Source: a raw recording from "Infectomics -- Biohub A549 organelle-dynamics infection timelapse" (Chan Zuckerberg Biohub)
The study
The archive films live human lung adenocarcinoma cells (A549) carrying a fluorescent organelle reporter, in 3D over time on a combined label-free and light-sheet microscope, uninfected or exposed to Zika or dengue virus. With this marker, 12 dengue fields (wells B2, C4) and 12 uninfected fields (wells B1, B4) are listed.

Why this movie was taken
It is one of many routine fields in that collection, not chosen for what it shows, and may be uneventful. Well B2 received dengue virus at MOI 5. Top panel: green is TOMM20 (mitochondria). A magenta viral sensor is listed, but this well shows only background in it, so no channel reports which cells are infected. Bottom panel: label-free phase of the same field, one plane. 33 frames, 28.3 min apart, from 3.5 to 18.58 h after infection (taking the archive's 'hours post perturbation' as the first frame); 0.178 µm per pixel. Green and magenta were not recorded in frames 19 and 29. Fluorescence is a projection that may miss part of the cells' depth, shown with fixed contrast and gamma 0.7; the brightest parts can saturate. Bleaching, drift and focus are uncorrected. Fields of one well may overlap.

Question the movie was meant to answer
Do the mitochondria and the cells' appearance change over these hours after dengue virus exposure, and if so how, compared with uninfected fields?

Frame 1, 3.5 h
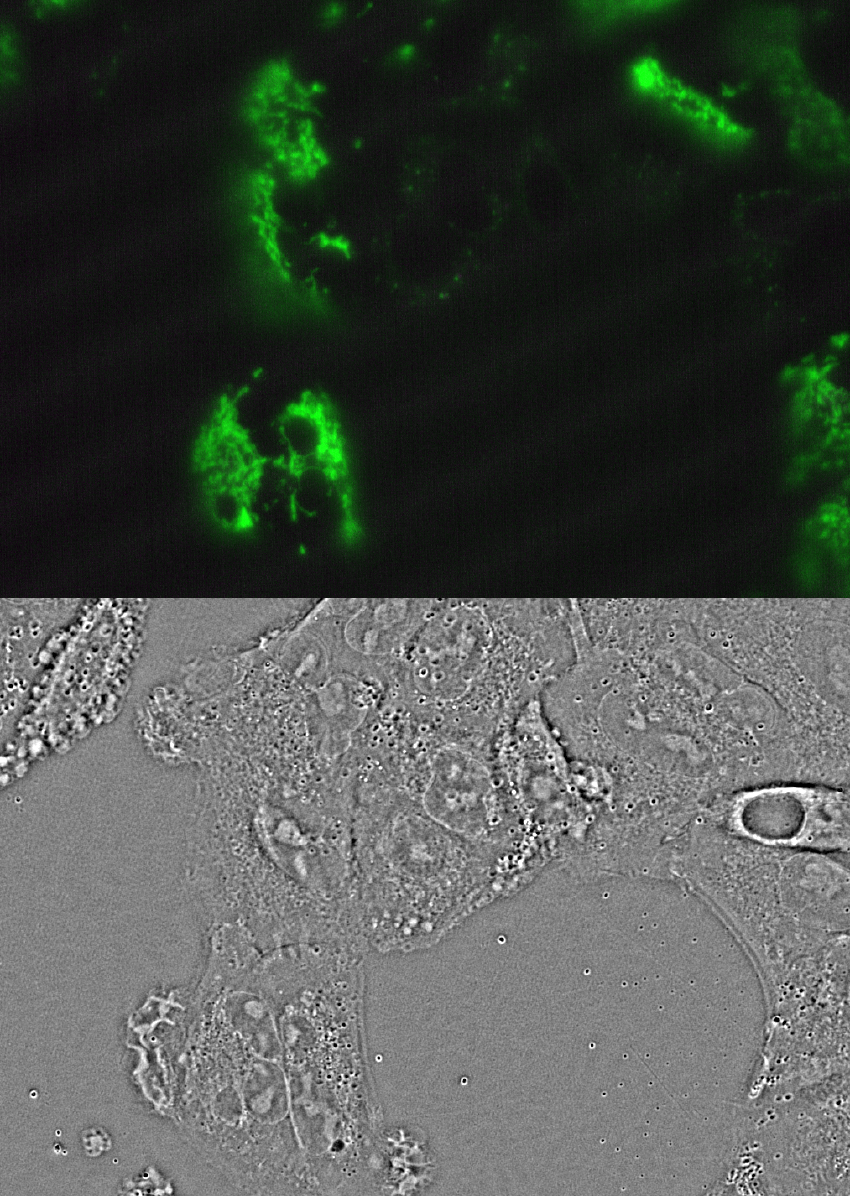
These are A549 cells, an epithelial line from human lung adenocarcinoma, growing as flat, adherent islands. TOMM20, an import receptor in the mitochondrial outer membrane, outlines mitochondria that supply ATP, host antiviral MAVS signalling and constantly fuse, divide and move along microtubules. Dengue virus enters by endocytosis and replicates on remodelled ER, which contacts mitochondria. In other work, dengue proteins have been reported both to elongate mitochondria by restraining DRP1-driven fission and to fragment them by cleaving mitofusins, so either change is plausible here.

At 3.5 h, viral translation and early replication are probably only beginning, and nothing shows which cells are infected. Most cells look intact: they stay spread, with clear nuclei, prominent nucleoli and many small granules or droplets, and some ruffle where they face open substrate. One compact, refractile cell contains a large rounded compartment, either a nucleus or a vacuole; it may be stressed, but this early I would not blame the virus.

Reporter level varies widely, so only a minority of cells reveal their mitochondria well. In the lower pair, short tubules crowd into dense networks that curve around dark, nucleus-sized gaps, with a few isolated pieces. This is the baseline, and attributing later changes to dengue will require the uninfected fields.

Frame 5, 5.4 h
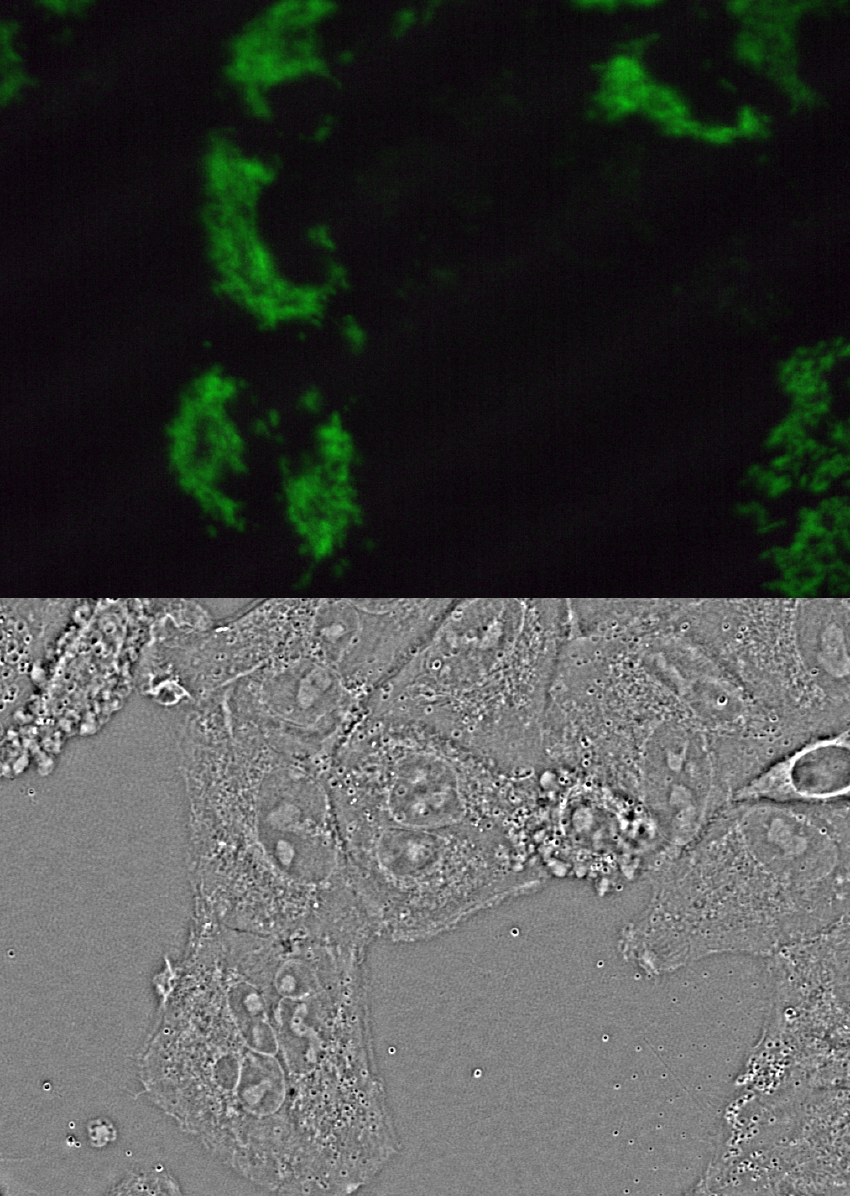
The island keeps remodelling through ordinary adhesion and motility, while mitochondria shift within cells without a sustained change in form. In the lower pair, the margin flattens and spreads as its large ruffle disappears, and the cell above the gap pushes a ruffled lamella into open substrate, probably driven by branched actin. Mitochondria follow these shape changes: in the cell above the pair they build into a crescent around the nucleus, and in the right cell of the pair they gather along one side, while tubules remain resolved through 4.9 h. The simultaneous dimming and blurring at 5.4 h looks like a focus or illumination change, so I would not read it as fragmentation or TOMM20 loss.

The clearest cell-level event is a granular cell at the gap's upper edge, which stays angular until 4.4 h, then rounds and blebs by 4.9 h. Its visible nucleus argues against mitosis; cortical contraction during detachment or early death are both possible. Infection cannot be assigned. The refractile cell persists, now more tapered.

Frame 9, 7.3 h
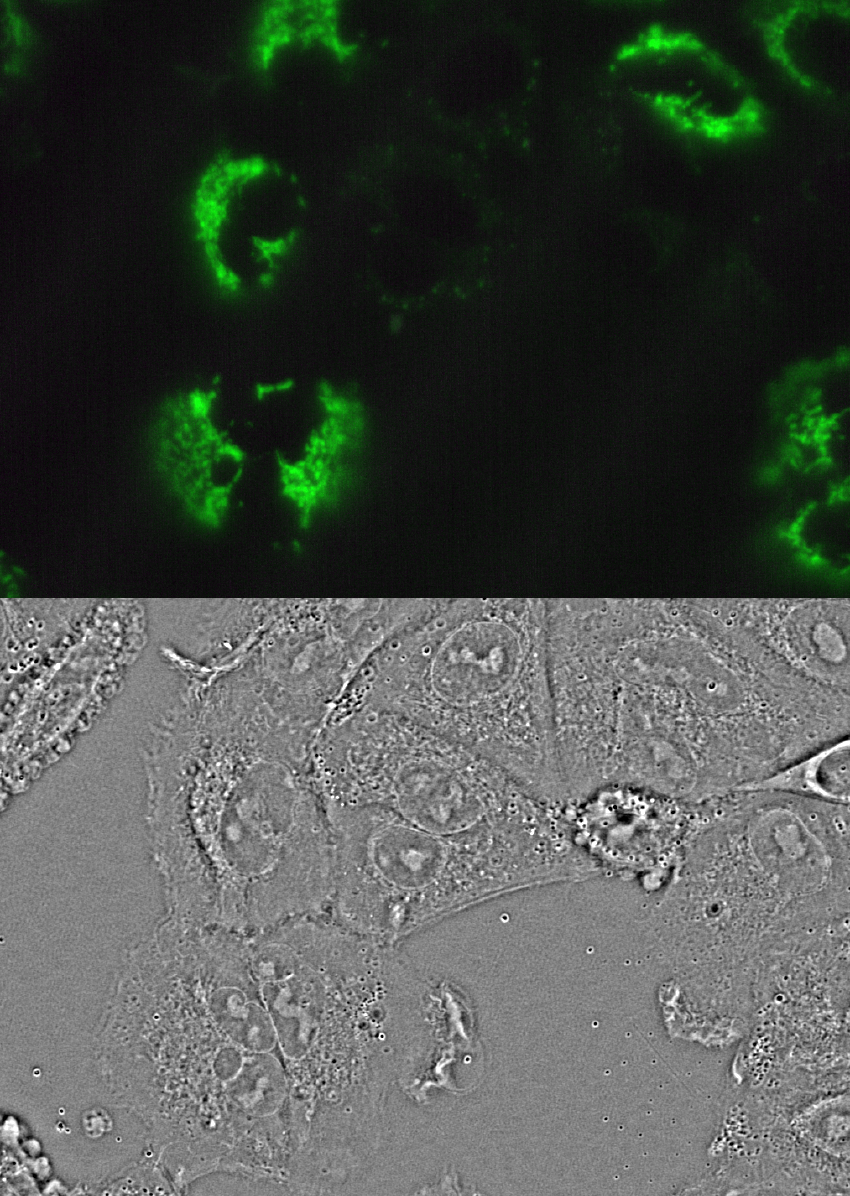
The cells keep their mitochondria in connected networks while their edges grow more active. Tubules resolve again from 5.9 h, supporting the earlier reading that 5.4 h was an imaging lapse. In the cell above the lower pair, the mitochondrial crescent tightens around the nucleus as phase granules collect on the same side from 6.3 h and the outer cytoplasm flattens into a broad lamella. Organelles probably concentrate in the thick perinuclear region as the margin thins. In the pair's left cell, mitochondria encircle a small rounded compartment beside the larger nuclei, perhaps a small nucleus or nuclear lobe.

The pair's right cell keeps a fairly straight free edge until 6.8 h, then throws a ruffled lamella roughly 20 µm into the gap by 7.3 h, probably through rapid branched-actin assembly.

The rounded cell stays compact and vacuolated. Its nucleus, still clear at 6.3 h, is hard to follow by 7.3 h under the overlying granules; sustained cortical contraction or early degeneration could explain this. None of it is specific to dengue.

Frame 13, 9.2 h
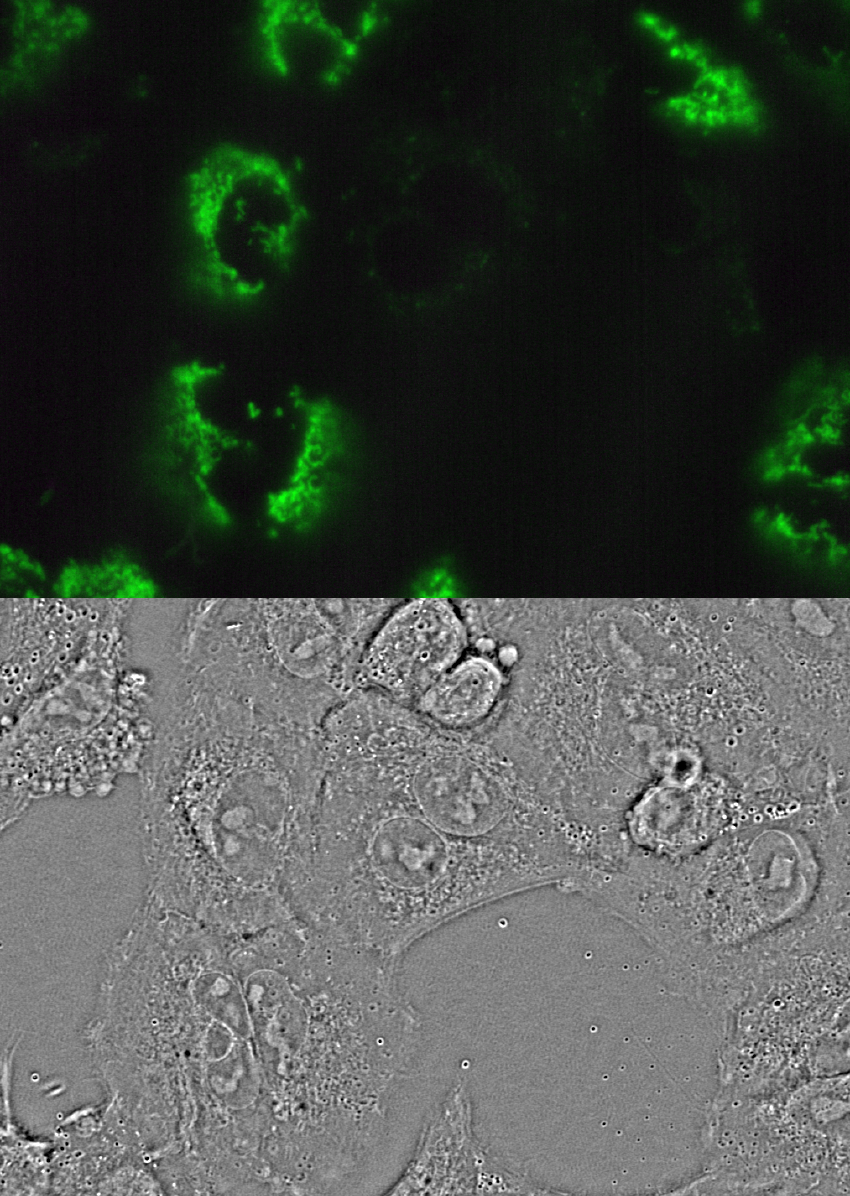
One cell in the upper centre of the island divides, the clearest event so far. It is flat with an intact nucleus through 7.7 h, then retracts its edges and loses its visible nuclear outline by 8.2 h. It becomes round by 8.7 h and by 9.2 h is two adjoining bodies, with blebs beside one. This timing fits mitosis, with actomyosin driving rounding and ring constriction; at least this cell was not arrested, though its infection status is unknown.

Mitochondria redistribute without collapsing. In the cell above the lower pair, the crescent extends into a nearly complete ring, with short tubules over or under the nucleus. The pair's networks narrow along the nuclei but keep tubules, and the few separate pieces resemble those at baseline, so I see no clear fragmentation.

The pair's right cell draws back about half of its 7.3 h lamella by 7.7 h but keeps roughly 10 µm of new ground, so the protrusion was partly consolidated. A tapered cell enters the gap from below behind a broad ruffle. The compact cell shows its nucleus and nucleolus clearly again by 8.2 h, which argues against degeneration. The refractile cell, already cut by the field's edge at 7.7 h and trailing a tapered tail, is out of view by 8.2 h; it probably moved out of the field.

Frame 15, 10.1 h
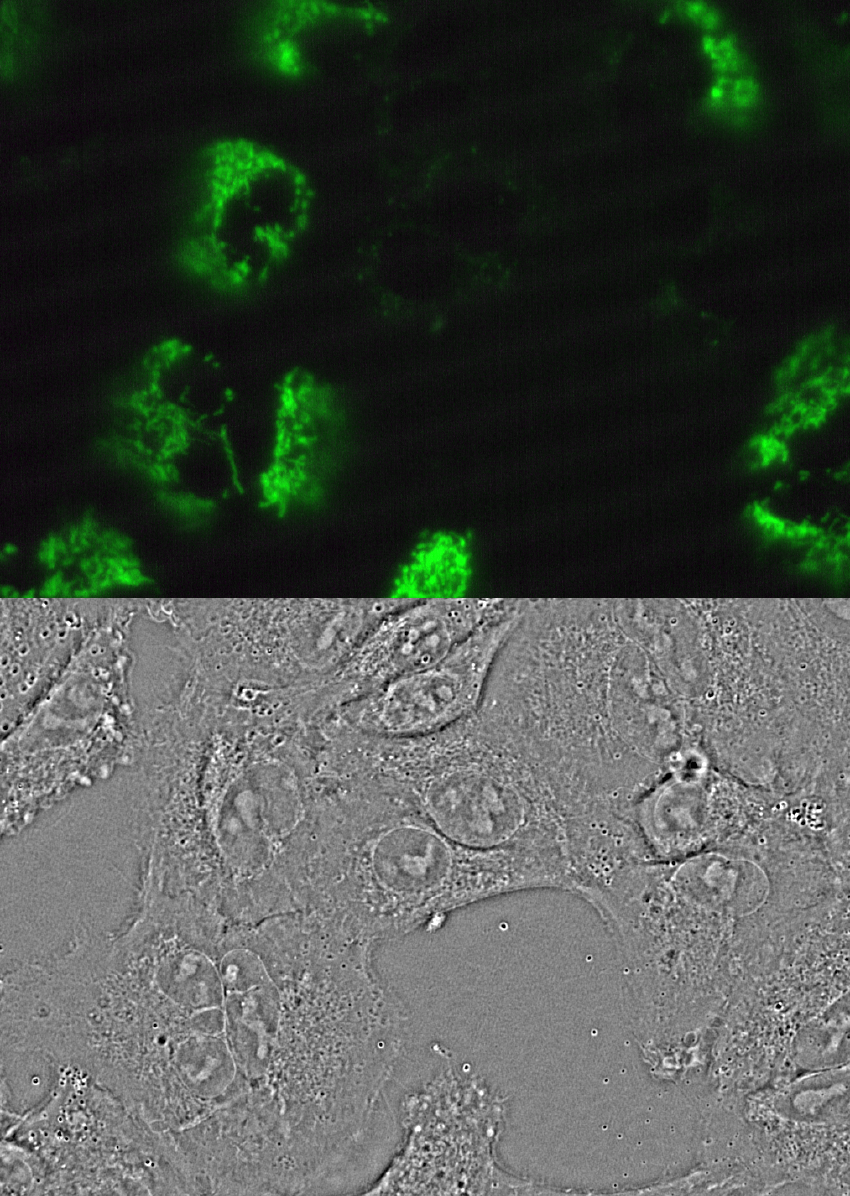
The dividing cell has completed mitosis. Its two round bodies flatten into elongated, adjoining daughters by 9.6 h, each with a nucleus and nucleoli still clear at 10.1 h, so nuclear envelopes have re-formed and adhesions are being rebuilt. The division was therefore productive, whatever that cell's infection status.

The tapered cell in the gap broadens behind a large ruffle at 9.6 h, which largely subsides by 10.1 h while the granular body, rich in TOMM20-labelled mitochondria, moves further in. This fits actin-driven protrusion followed by organelle transport. A second ruffle on the gap's opposite border also shrinks, so that protrusion was brief.

In the pair's left cell, mitochondria spread between the nuclei, and one tubule of about 13 µm appears beside them by 10.1 h. Fusion, stretching or movement into view could explain it; a single tubule does not show dengue-driven elongation.

The compact cell above the gap, probably the one that rounded earlier, stays rounded with a clear nucleus and a vacuolated body attached at its edge, so it remains contracted but intact.

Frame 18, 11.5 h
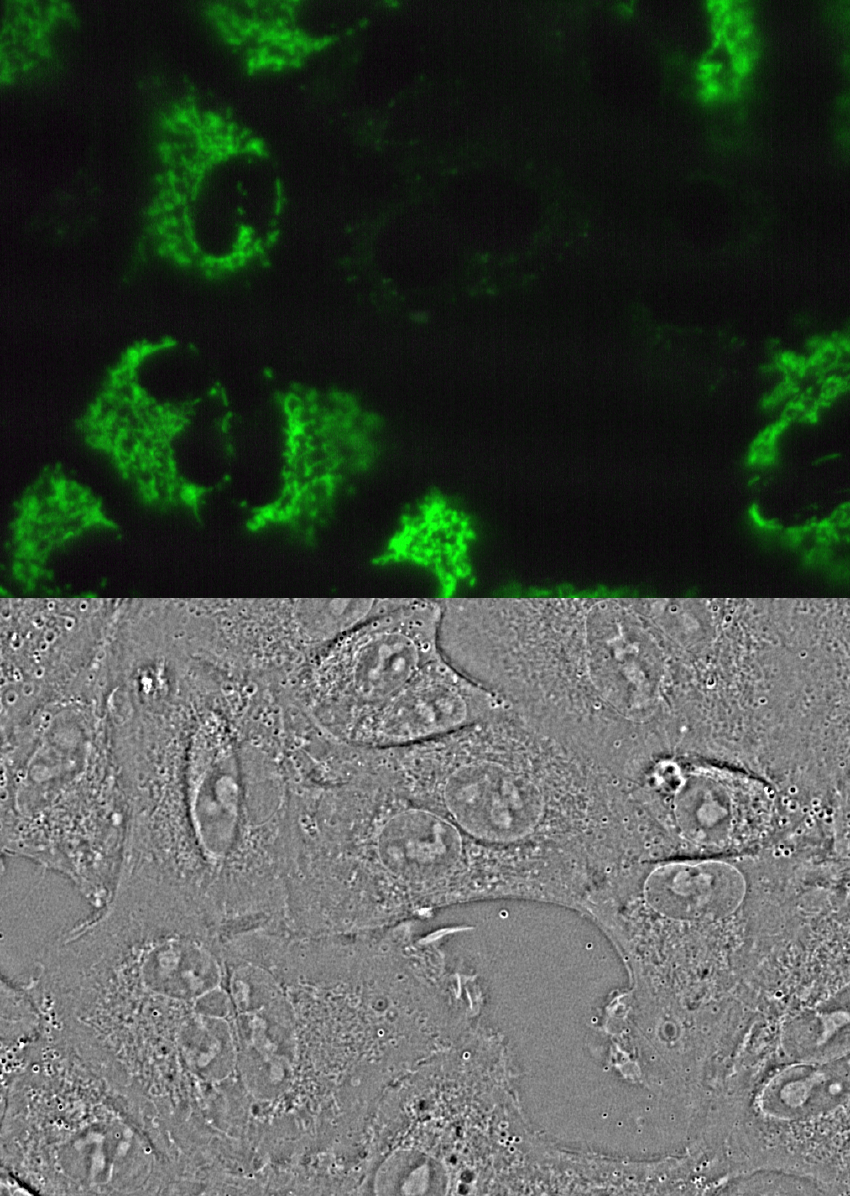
The cells are closing the gaps in the island by spreading; the open area of the central gap roughly halves, from about 1,600 to 800 µm², between 10.1 and 11.5 h. The mitochondria-rich cell entering from below throws up a ruffle by 10.6 h, then flattens. Its nucleus is visible inside the advancing cell by 11.5 h, so the body follows the margin, as expected of actin-driven protrusion secured by new adhesions. The pair's right cell advances roughly 12 µm into the same gap, mostly after 11.0 h. The ragged cell at the island's upper left also flattens, narrowing a second gap.

Mitochondria stay in dense networks of short tubules, which fan outward with the cytoplasm. The long tubule at 10.1 h appears joined to branches at 10.6 h, and only short pieces lie there afterward. Fission or movement out of the imaged depth could explain that; it shows neither sustained elongation nor general fragmentation.

The compact cell keeps a clear nucleus and begins to lengthen despite the vacuolated body at its edge, which argues against degeneration. I see no dengue-specific injury.

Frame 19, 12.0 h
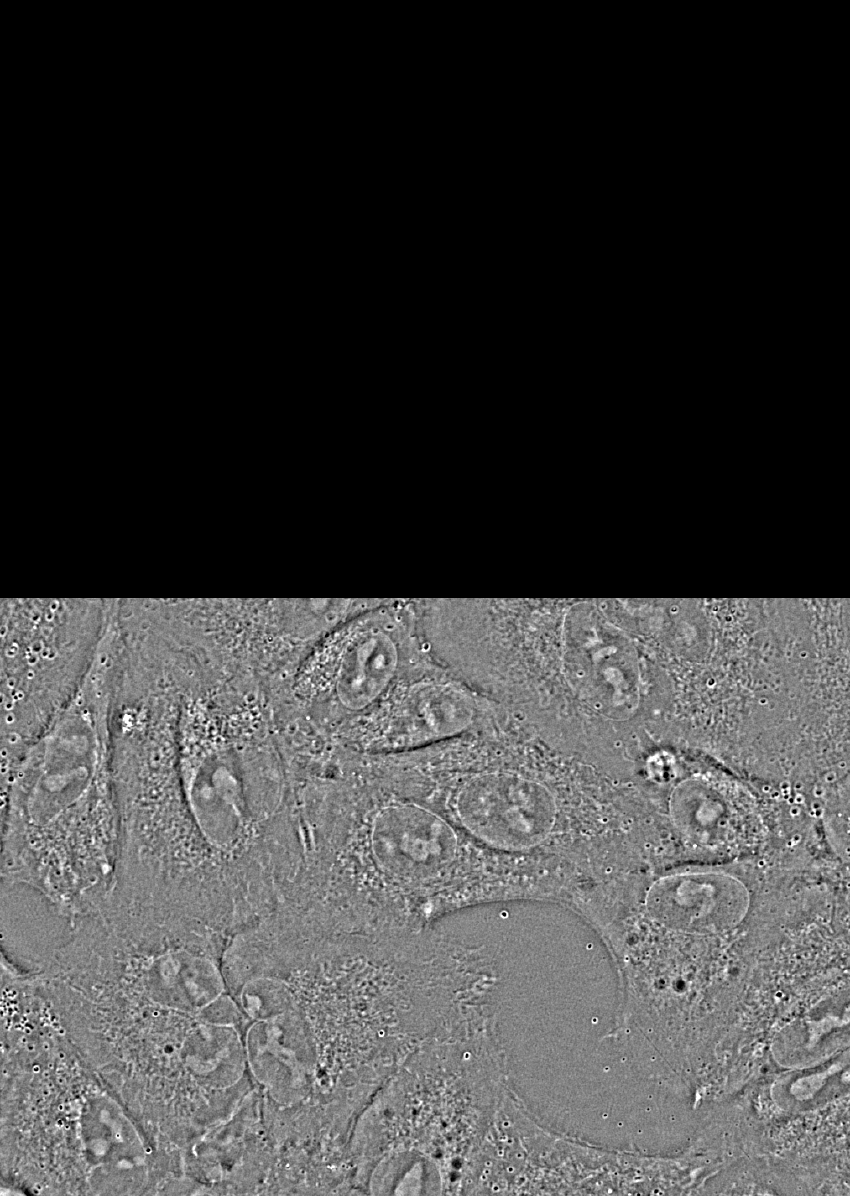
The cells keep spreading and remodelling their contacts, but mitochondria were not recorded at this time, so the missing TOMM20 signal says nothing about loss or shape change. The upper-left cell lengthens and its sides draw in while its lower margin advances, shrinking the small gap at the field's edge. Contraction along the cell body coupled to forward protrusion could produce that combination.

Around the larger gap, the ruffles mostly subside. The pair's right cell keeps a low, granular front beside the cell entering from below, so its advance holds for now as the membrane folds flatten. The opposite border loses its ruffles and becomes smooth, so that protrusion did not progress.

The compact cell looks flatter, with a rounder, clear nucleus, further supporting recovery, although its vacuolated body remains. Both daughters keep intact nuclei. Dark droplets stand out in two cells near the gap; focus may explain this, and they are not evidence of infection.

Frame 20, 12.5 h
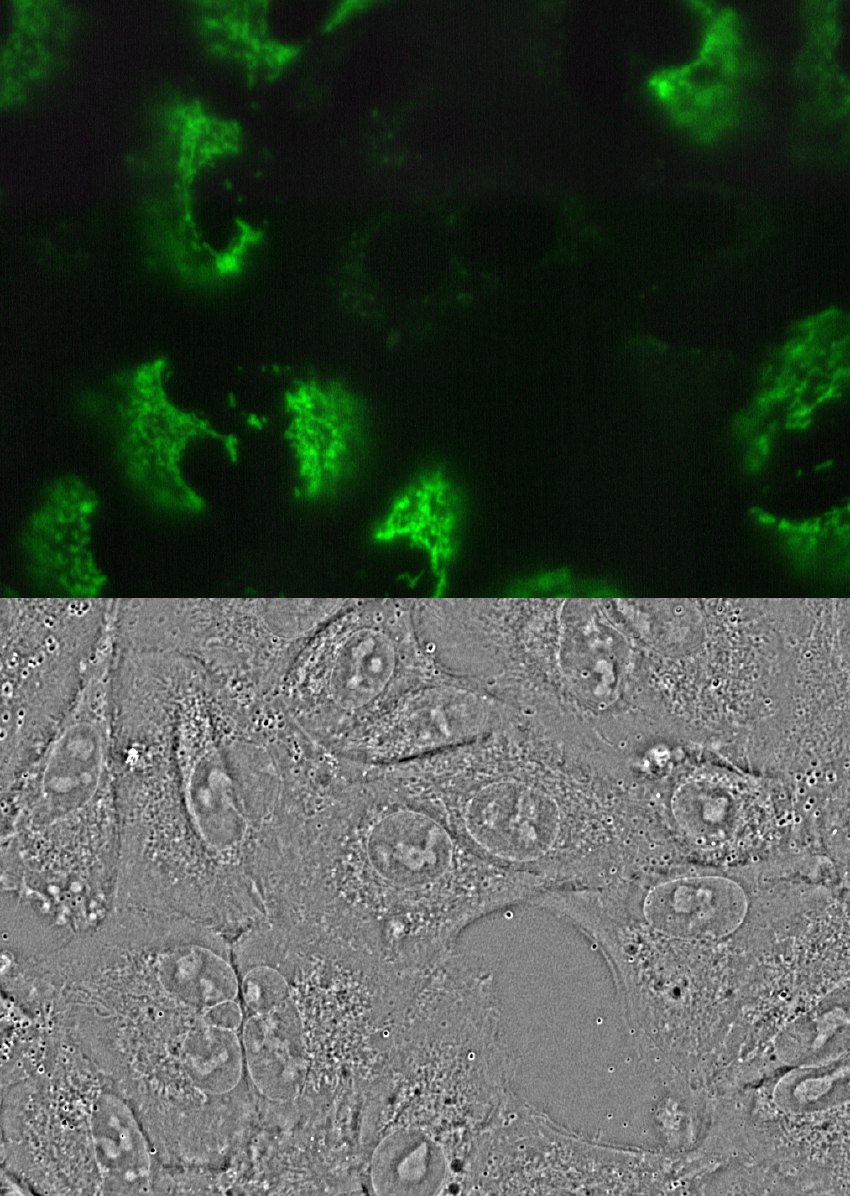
The mitochondria have kept their form through the unrecorded interval. TOMM20 again outlines dense networks of short tubules with a few isolated pieces, much as at baseline, so there is no sign of general fragmentation or collapse by 12.5 h. Their placement follows nuclei and cytoplasm: in the pair's left cell a strand runs between the two nuclei toward the small compartment, while the right cell's network lies on the side facing the gap, where its front has advanced. In the cell above, the earlier near-complete ring is now an open crescent, probably organelle repositioning, though limited imaging depth could hide part of it.

The right cell's front loses its remaining folds but largely holds its position. A new granular ruffle appears at the gap's lower opposite border, and bright vesicles gather at the upper-left cell's lower end; macropinocytosis during ruffling is possible, but unproven. The dark droplets fade as nuclear outlines sharpen, supporting the focus explanation. Nothing here is specific to dengue.

